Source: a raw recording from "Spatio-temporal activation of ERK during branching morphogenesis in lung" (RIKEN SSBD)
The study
The authors image ERK activity in embryonic mouse lung epithelium carrying a cytoplasmic FRET biosensor, hyBRET-ERK-NES. The collection covers isolated buds compressed along or across their long axis, planar cultures stretched or compressed, and one bud imaged with SiR-actin under FGF1 plus a MEK inhibitor.

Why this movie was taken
It is the perpendicular case of the bud compressions. A bud tip in Matrigel with 500 ng/mL FGF1, in a PDMS chamber, is compressed uniaxially by 33% perpendicular to its proximal-distal axis. Two-photon, one plane, 0.588 µm/pixel. Left: YFP (FRET) emission, grey; nuclei are unlabelled. Right: YFP/CFP ratio, blue (1.16, low ERK activity) through green to red (1.82, high), brightness following fluorescence; colour in dim areas or debris is unreliable, and colours cannot be compared between movies. Seven frames, about 5.6 min apart, 0 to 34 min. Frame 1 precedes compression, applied between frames 1 and 2; frames 3 and 4 are black (no image). Frames 2, 5, 6 and 7 are at about 5.5, 22, 28 and 34 min by file clocks; the archive instead labels them 2, 10, 20 and 30 min after compression. They are separate, hand-refocused, unregistered acquisitions, so position, section and brightness can jump. Background is subtracted per frame and the ratio smoothed.

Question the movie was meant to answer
Does the ERK biosensor ratio in the bud epithelium differ before and after perpendicular compression, and if so, where and when?

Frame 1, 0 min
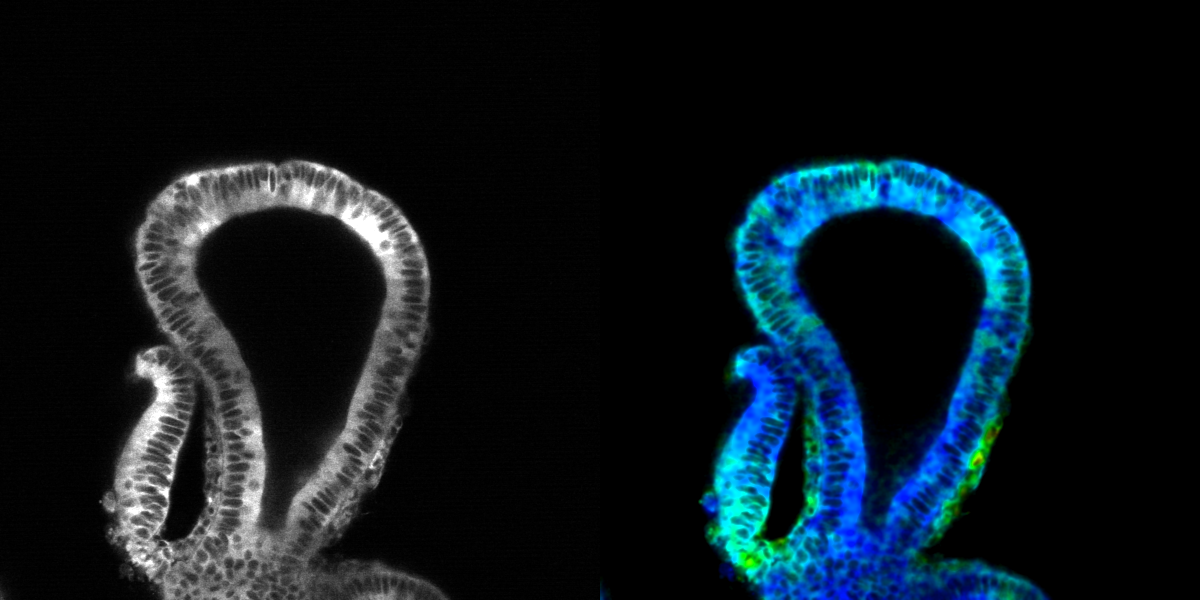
This is a bud of embryonic mouse lung epithelium, a closed tip around a fluid-filled lumen. Its wall is one layer of tall, crowded cells. The biosensor is kept out of nuclei, so these appear as dark, elongated profiles, mostly in the basal half facing the Matrigel, with cytoplasm-rich apical ends lining the lumen. The flatter cells along the outside of the stalk are probably leftover mesenchyme. In the adjoining flap, which joins the explant at the base of the bud, the nuclei lie toward the gap beside the bud, so that gap is probably basal space and the flap an epithelium cut open.

In the lung, mesenchymal FGF10 acts through FGFR2 and Ras-Raf-MEK to activate ERK, which supports growth and branching. Here FGF1 in the medium supplies that drive everywhere, so local differences must come from the cells or their mechanics. Squeezing across the long axis should narrow the bud and change wall curvature and cell strain, testing whether geometry alters ERK.

Before compression the bud is rounded and open, about 175 µm across, with a smooth wall. The FRET ratio is low throughout the bud on this movie's scale: about 1.28, in patches, around the distal tip and shoulders, and lowest, about 1.21, along the stalk. The outer stalk cells read highest, but they are dim and not bud epithelium. This single frame is the only baseline.

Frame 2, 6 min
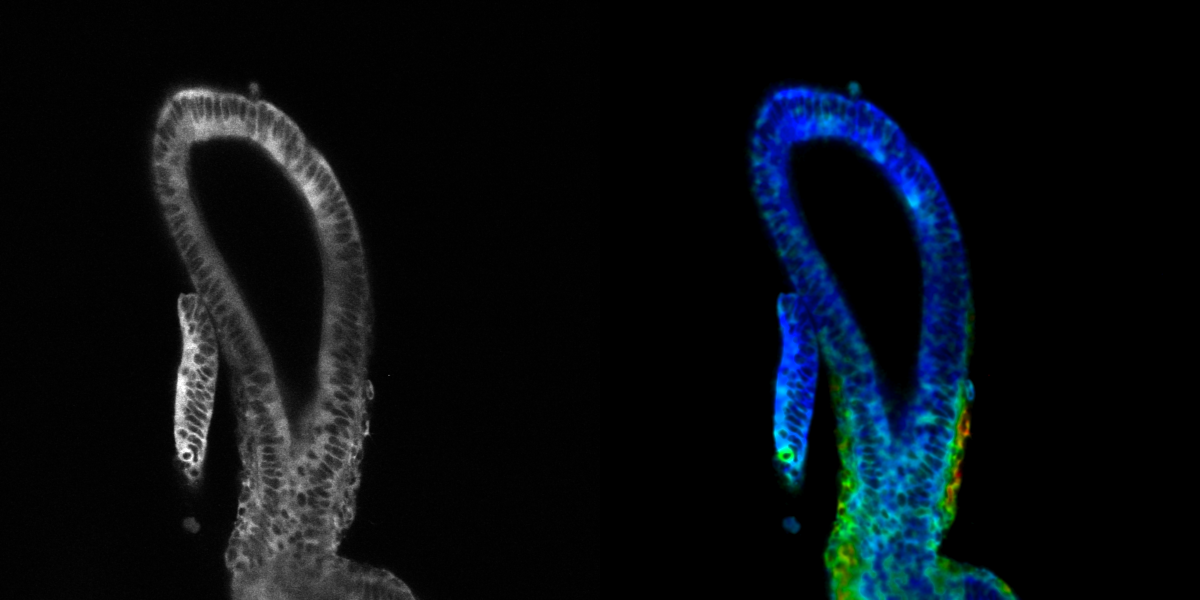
The squeeze has turned the rounded bud into a long, narrow one. It is about a third narrower, 115 µm against 175 µm, close to the strain imposed. Its lumen is a slender teardrop, the tip bends more tightly, and the flanks are straighter. The bud wall remains continuous, with tall cells and basal nuclei, so it deforms without tearing. One flank looks thinner, through stretching or a different section plane. The flap no longer joins the explant in this plane, so the section has shifted or its base has torn.

About 5.5 min after compression, the biosensor reports no early ERK rise in the distal bud. Its ratio has dropped slightly around the tip and shoulders, from about 1.28 to 1.20, while the closed stalk has risen from about 1.21 to 1.27, reversing the baseline gradient. So the sharper tip has not yet raised ERK, although in isolated E12.5-13.5 lung epithelium fed FGF10, ERK activity is higher where curvature is higher (PMC11364422). A fall this fast is feasible, since phosphatases can reverse ERK signalling within minutes, and lost wall tension could be a trigger. The cut flap, which has no lumen to squeeze, drops a little too, so handling may contribute. The opposite stalk change argues against one uniform optical shift, but the new section could account for some of it. The higher outer stalk cells are dim and weak evidence.

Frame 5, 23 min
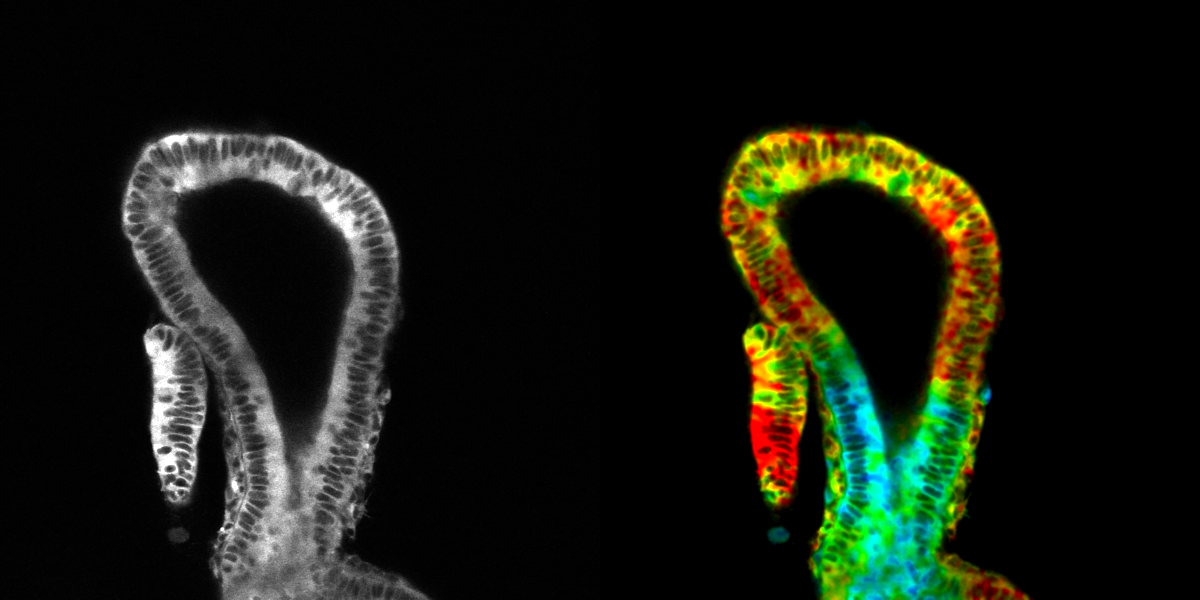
By about 22 min, the distal epithelium has strongly raised its ERK biosensor ratio, to about 1.7, well above its pre-compression 1.28. The rise covers the tip and both flanks, then falls away over a few cells, some 25-40 µm, where the wall narrows into the stalk. The stalk has risen too, but only to about 1.3-1.45. Such a step argues against a purely uniform optical shift, although refocusing may inflate the size of the change. With no image between 6 and 22 min, its onset and speed are unknown.

The flanks read at least as high as the tip, whose luminal side keeps lower patches, so sharp tip bending does not explain the pattern. The flap, without a lumen, rises just as far, and its lower part reaches the top of the scale. The neighbouring branch at the stalk base rises as well, though it is dim. So some of the trigger is probably shared across the explant, such as handling or recovering FGF1 signalling. Responding epithelium lies mostly bare against Matrigel, whereas outer cells sheath the stalk; FGF access or distal identity may set competence.

The bud also looks wider and blunter than at 6 min, back to about 160 µm across, through partial recoil or a different section.

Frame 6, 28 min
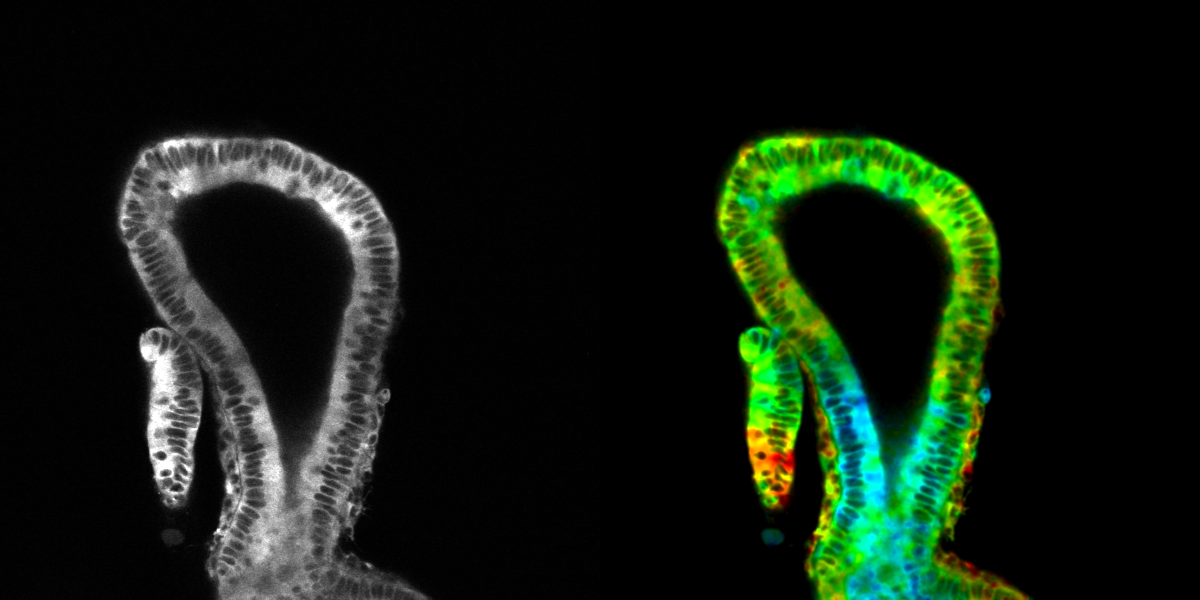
The distal epithelium is coming down from its ERK peak. In under six minutes the biosensor ratio has fallen from about 1.7 to 1.55 around the tip and both flanks, with slightly higher patches lingering along the flanks. The bud's shape and nearly the same cells are still in view, so ERK activity is not simply tracking curvature or held strain. A transient pulse fits better, probably ended by ERK's negative feedback on SOS and RAF and by phosphatases, while FGF1 may sustain the remaining activity.

The stalk drops only slightly and stays above baseline, and the boundary with it stays at about the same level. That persistence supports a real difference in competence between distal and stalk cells, although a small acquisition offset could add to the fall. The flap also declines along its length, with its free lower end falling too but remaining its highest part, and the dim neighbouring branch declines as well. The pulse therefore still looks partly shared, and compression cannot be singled out as its cause.

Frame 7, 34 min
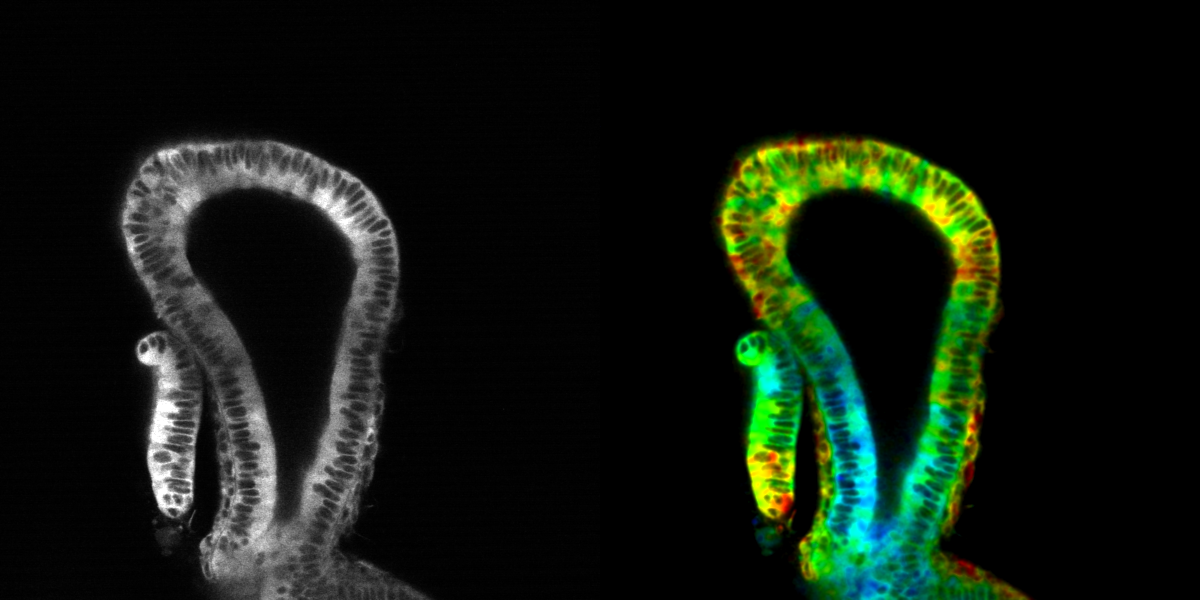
By 34 min, ERK activity is concentrated in the distal cap. The biosensor ratio rises modestly again around the tip and shoulders, from about 1.55 to 1.6, staying below the 23 min peak but above baseline. Meanwhile the lower flanks dim, and on the flank beside the flap the high zone retreats a few cells toward the tip. The stalk changes little and, at about 1.3-1.45, still sits above its 1.21 baseline. The flap does not join the rise: its ratio falls along its whole length. Opposite changes in one acquisition argue against a uniform offset, although the distal wall is dimmer and sectioned slightly differently.

The rebound weakens my single-pulse reading at 28 min. ERK may instead fluctuate around a raised distal level, with FGF1 drive countered by delayed negative feedback, but samples this sparse cannot establish pulses. In the companion bud, before its compression, the tip ratio stayed within about 0.02 for 18 min under the same FGF1, so swings this large need not be resting behaviour.

Overall, the distal epithelium differs from baseline: an early dip, then a higher, fluctuating ratio, while the stalk shows a smaller rise that is sustained. Without an uncompressed control for this bud, compression remains only a possible cause.

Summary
The bud is a one-layer epithelial tube with a closed tip. FGF1 in the medium probably drives Ras-Raf-MEK-ERK signalling through FGFR2, and the FRET biosensor reports the activity that results. At 0 min the bud is rounded, with a low ratio that is slightly higher distally (about 1.28, against 1.21 in the stalk). At about 6 min the compressed bud is roughly a third narrower, yet its wall stays continuous; the distal ratio has dropped to 1.20 while the stalk has risen slightly. By 23 min the bud is again almost as wide as at baseline, and the tip and flanks read far above it, near 1.7, while the stalk changes much less. At 28 min this distal signal falls to about 1.55. At 34 min it rises again to about 1.6 around the tip and shoulders as the lower flanks decline.

ERK thus moves in both directions within minutes, which fits FGF drive countered by negative feedback and phosphatases, although neither was tested here. The cut flap shares the early dip and the 23 min rise, but not the final rebound.

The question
Partly. The ratio differs before and after compression: the distal epithelium is lower at 6 min, strongly higher along the tip and flanks at 23 min, and still above baseline at 28 and 34 min, with the last rise confined to the tip and shoulders. The stalk shows a smaller rise, already slight at 6 min and sustained at about 1.3-1.45 from 23 to 34 min.

The movie does not show that compression caused this. It has one baseline frame, no image between 6 and 23 min, refocused acquisitions and no uncompressed control. The flap, which has no lumen to squeeze, also dips and rises, and a dim neighbouring branch rises at 23 min, so handling or a shared FGF response could contribute. In the companion bud the uncompressed tip held within about 0.02 for 18 min, so resting fluctuation is a less likely explanation, but that bud was not refocused during its baseline. The onset is unknown, and sharper tip curvature alone does not explain the pattern.

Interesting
1. The high-ERK zone ends within a few cells at the top of the stalk, at 23 and 28 min. Distal identity, FGFR2 level or FGF access could set this limit. The boundary is fairly certain, its cause is not. Staining for SOX9, SOX2 and FGFR2 after imaging, or adding FGF1 to bare stalk epithelium, would test it.

2. The bud is narrowest when distal ERK is lowest, and ERK is high once the bud has widened. Recoil, lumen refilling or release of strain might trigger ERK. Curvature alone predicts the reverse of the early dip, since ERK rises with curvature in FGF10-fed E12.5-13.5 epithelium (PMC11364422). In the companion bud, compressed along its axis, the flattened tip instead loses ERK signal steadily. Confidence is low, because the section may have changed and the flap rises too. Continuous volumetric imaging with chamber strain tracked, plus a compress-and-release series, would separate these.

3. A few luminal-side patches near the tip stay lower than their neighbours at 23 and 28 min, some beside dark rounded profiles near the lumen. They could be cells rounding up for division, or apical cytoplasm with less active ERK. Confidence is low, since ratio smoothing blurs single cells. A nuclear marker, a phospho-dead biosensor and phospho-ERK staining would help.

